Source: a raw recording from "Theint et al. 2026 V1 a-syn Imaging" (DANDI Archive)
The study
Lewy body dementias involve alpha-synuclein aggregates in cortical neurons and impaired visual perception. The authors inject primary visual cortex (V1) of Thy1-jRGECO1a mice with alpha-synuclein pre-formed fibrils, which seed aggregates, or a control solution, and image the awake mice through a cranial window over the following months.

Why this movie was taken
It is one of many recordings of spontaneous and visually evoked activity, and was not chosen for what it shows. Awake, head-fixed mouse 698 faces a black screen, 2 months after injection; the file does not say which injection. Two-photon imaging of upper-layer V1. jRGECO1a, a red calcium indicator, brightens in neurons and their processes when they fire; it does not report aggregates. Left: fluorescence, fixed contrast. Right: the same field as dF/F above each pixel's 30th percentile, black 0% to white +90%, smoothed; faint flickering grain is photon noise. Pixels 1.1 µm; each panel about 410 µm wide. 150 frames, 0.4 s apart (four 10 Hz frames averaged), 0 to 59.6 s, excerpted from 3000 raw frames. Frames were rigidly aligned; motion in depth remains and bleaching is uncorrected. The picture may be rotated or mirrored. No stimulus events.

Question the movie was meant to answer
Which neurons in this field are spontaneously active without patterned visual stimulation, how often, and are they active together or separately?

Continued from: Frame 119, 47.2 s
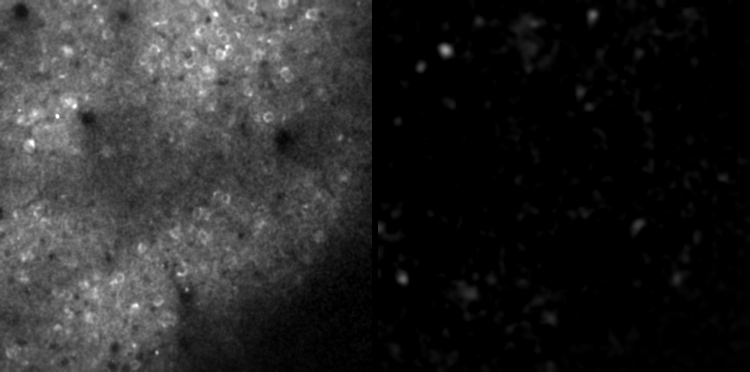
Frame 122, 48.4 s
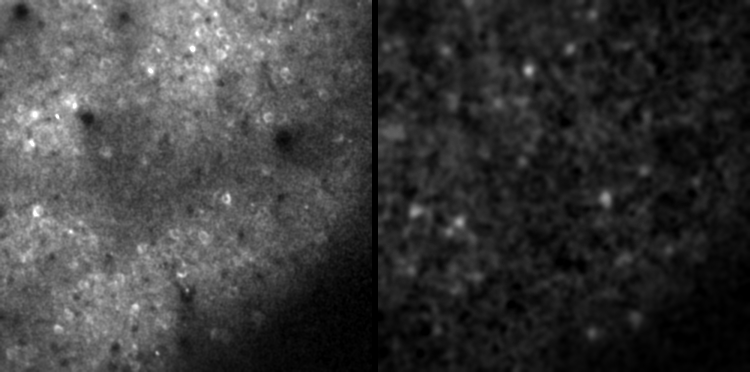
The network stays nearly silent through 48.0 s apart from brief, staggered firing, then several neurons become active together at 48.4 s as neuropil rises by about 10% across most of the field. One soma near the right side flares only at 47.6 s. A ring-shaped neuron just above the lower vessel flares only at 48.0 s; it was in focus before and remains so, making a short burst likely. The upper-left soma dims, recovers at 48.0 s and dims again at a fixed position, probably through renewed spiking.

At 48.4 s a ring already in focus about 90 µm down and left of the right-hand vessel brightens, probably through firing. Toward the left edge, a soma lights as its neighbour, under 20 µm away, goes dark, so even these close cells do not fire as a unit.

The neuropil rise coincides with a third shift to the depth occupied near 11 and 37 s. Outlines change in the upper cluster and at lower left, and the upper-cluster-margin neuron and the cells down and left of both vessels reappear at their earlier positions. A few rings persist, so some arousal-linked input is possible, but refocusing is the likelier source of the broad rise. Two faint somata now visible in the shaded corner show that neurons lie there too.

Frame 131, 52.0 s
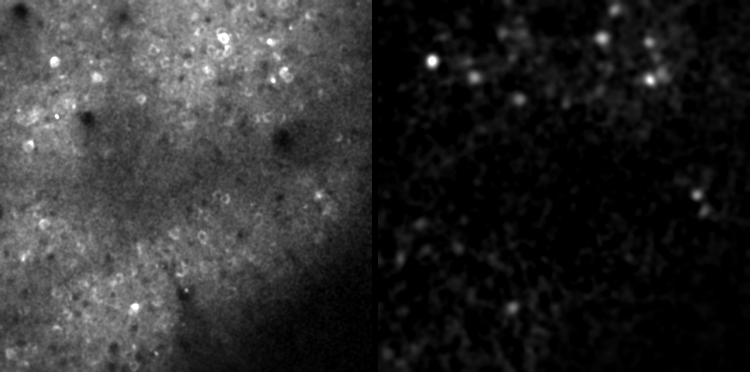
The busy spell continues at the displaced depth, and several neurons of the 37 s episode are strong again at the same sites: the one at the upper cluster's left margin at 48.8 and 50.0 s, two below the left-hand vessel at 48.8 to 49.2 and 50.0 s, and an upper-left one at 50.4 s. They peak in different frames, so refocusing alone does not explain them, but their joint return cannot be called an ensemble without knowing the depth.

A close pair down and left of the right-hand vessel also keeps separate schedules. The upper one is lit from 48.4 s and is joined at 49.2 s by a strong flare about 30 µm away. At 50.0 and 50.4 s only the upper one remains, both are lit at 50.8 s, mainly the lower at 51.2 s, and neither at 52.0 s. The return suggests renewed spiking, with shared input or a local connection possible.

By 52.0 s the tissue has left that depth and about eight somata across the upper field are lit together, while neuropil is near baseline. The brilliant upper-left soma appears as a ring at 51.6 s and fills by 52.0 s beside a bright spot that stays sharp, so it is probably firing. Loose coactivity is plausible.

The neuropil is highest at 48.4, 50.0 and 50.8 s and lower between, without a regular beat.

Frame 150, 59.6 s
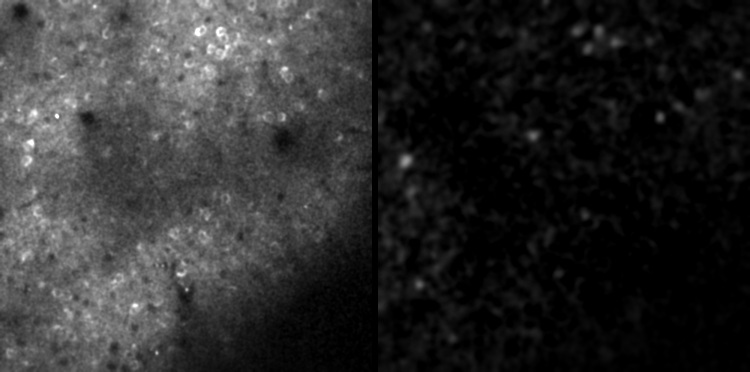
The network ends as it began, sparse and staggered, with one more brief overlap. By 53.2 s most of the upper-field group of 52.0 s has lost its signal. The brilliant upper-left cell shrinks back to a faint ring by 52.8 s while a bright spot beside it stays sharp, as expected when a burst ends and calcium is cleared. One upper-right neuron of that group keeps returning and is strongest at 56.4 s. A neuron below and right of the right-hand vessel, already lit at 52.0 s, stays strong from 52.4 to 54.0 s, dims by 54.8 s and is strong again at 55.6 to 56.0 s, probably through sustained, renewed spiking. At 55.6 s two other somata on the right join it, with more at 56.0 s and little neuropil rise, and all have dimmed by 57.2 s. One just above that vessel keeps a visible ring and is weakly lit again at 58.4 and 59.6 s, so it probably fired repeatedly. At 57.6 s the whole field briefly dims.

At 59.6 s only a left-edge soma and weaker spots remain, including several in the upper cluster. Over the minute, neurons mostly fire in bursts lasting one or two frames with changing partners. The busiest spells, near 11, 37 and 50 s, coincide with the same shift of the tissue in depth, so loose shared input is possible but not separable there from refocusing.

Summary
Upper-layer neurons of awake V1 fire sparsely, mostly in staggered bursts seen for one or two 0.4 s frames, on changing schedules. Spikes admit calcium, which brightens jRGECO1a in somata and processes; in Thy1 lines the signal halves in about 0.1 to 0.2 s (PMC6181368), so cells lit for seconds keep spiking. About a dozen neurons are lit at 0.0 s, and different ones take over. Strong single-cell bursts follow at 8.8, 16.4, 24.0, 34.8, 40.4 and 44.0 s. At 34.8 s a thin process lights with its soma, probably a dendrite carrying back-propagating spikes. One neuron beside the shaded corner fires repeatedly across the minute.

Three busier spells, at about 10 to 12.8, 35.2 to 38.8 and 48.4 to 50.8 s, bring 10 to 15 lit somata per frame instead of 4 to 5 and neuropil raised by 8% on average. In all three the tissue shifts to nearly the same other depth, and several cells reappear at the same positions. Arousal and refocusing cannot be separated there. Near-silences at 13.6 to 14.0, 39.6 to 40.0 and 47.2 s follow returns toward the usual depth.

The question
The movie answers this partly. About 150 soma-sized sites across the illuminated field stand clearly above their surroundings at least once, most of them in one to six separate events; some are changes of focus, so these are not firing rates. The shaded corner is largely untested. Activity is mainly separate: strong cells peak in different frames and change partners. Outside the busy spells, overlap is modestly greater than when each cell's events are shifted randomly in time in three stretches (0 to 9.2, 14.4 to 34.8, 52 to 59.6 s) but not at the steady intermediate depth (40.4 to 46.4 s), so loose shared input is likely but unproven, because residual motion could do the same. No convincing field-wide volley appears. Neither injection effects nor aggregates can be judged.

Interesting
1. Neighbouring neurons overlap without matching, as at 34.8 to 38.4 s, 43.6 to 44.4 s and 48.4 to 51.2 s. They may share input or connect locally. I am fairly sure of the separate schedules, but unsure of any link. One pair near the left-hand vessel lights twice in the same order, at 10.8 to 11.2 and 34.8 to 35.2 s, which could be a repeated sequence or focus moving past two cells. Longer volumetric imaging with time-shuffled controls, then single-cell optogenetic stimulation, could test it.

2. Roughly a third of the active sites in the 37 s spell match each of the other two, against 1 or 2 of 27 in four quiet windows. This could be a movement-linked ensemble or simply the cells lying at that depth. Running shifts V1 in depth (PMC7318612), yet in darkness only about 28% of its excitatory neurons respond to running (PMC5030095). Confidence in the depth shift is high, in an ensemble low. A calcium-insensitive marker with a reference volume, and pupil and locomotion records, would separate these.

3. A few compact bright spots, including one beside the left-hand vessel, persist from 0.0 to 59.6 s without obvious dF/F. They might be indicator in lysosomes, reported for these Thy1 lines (PMC6181368) and in LAMP1-positive puncta (PMC4846379), or autofluorescent lipofuscin. Confidence is low; indicator-negative controls and LAMP1 staining could test this.

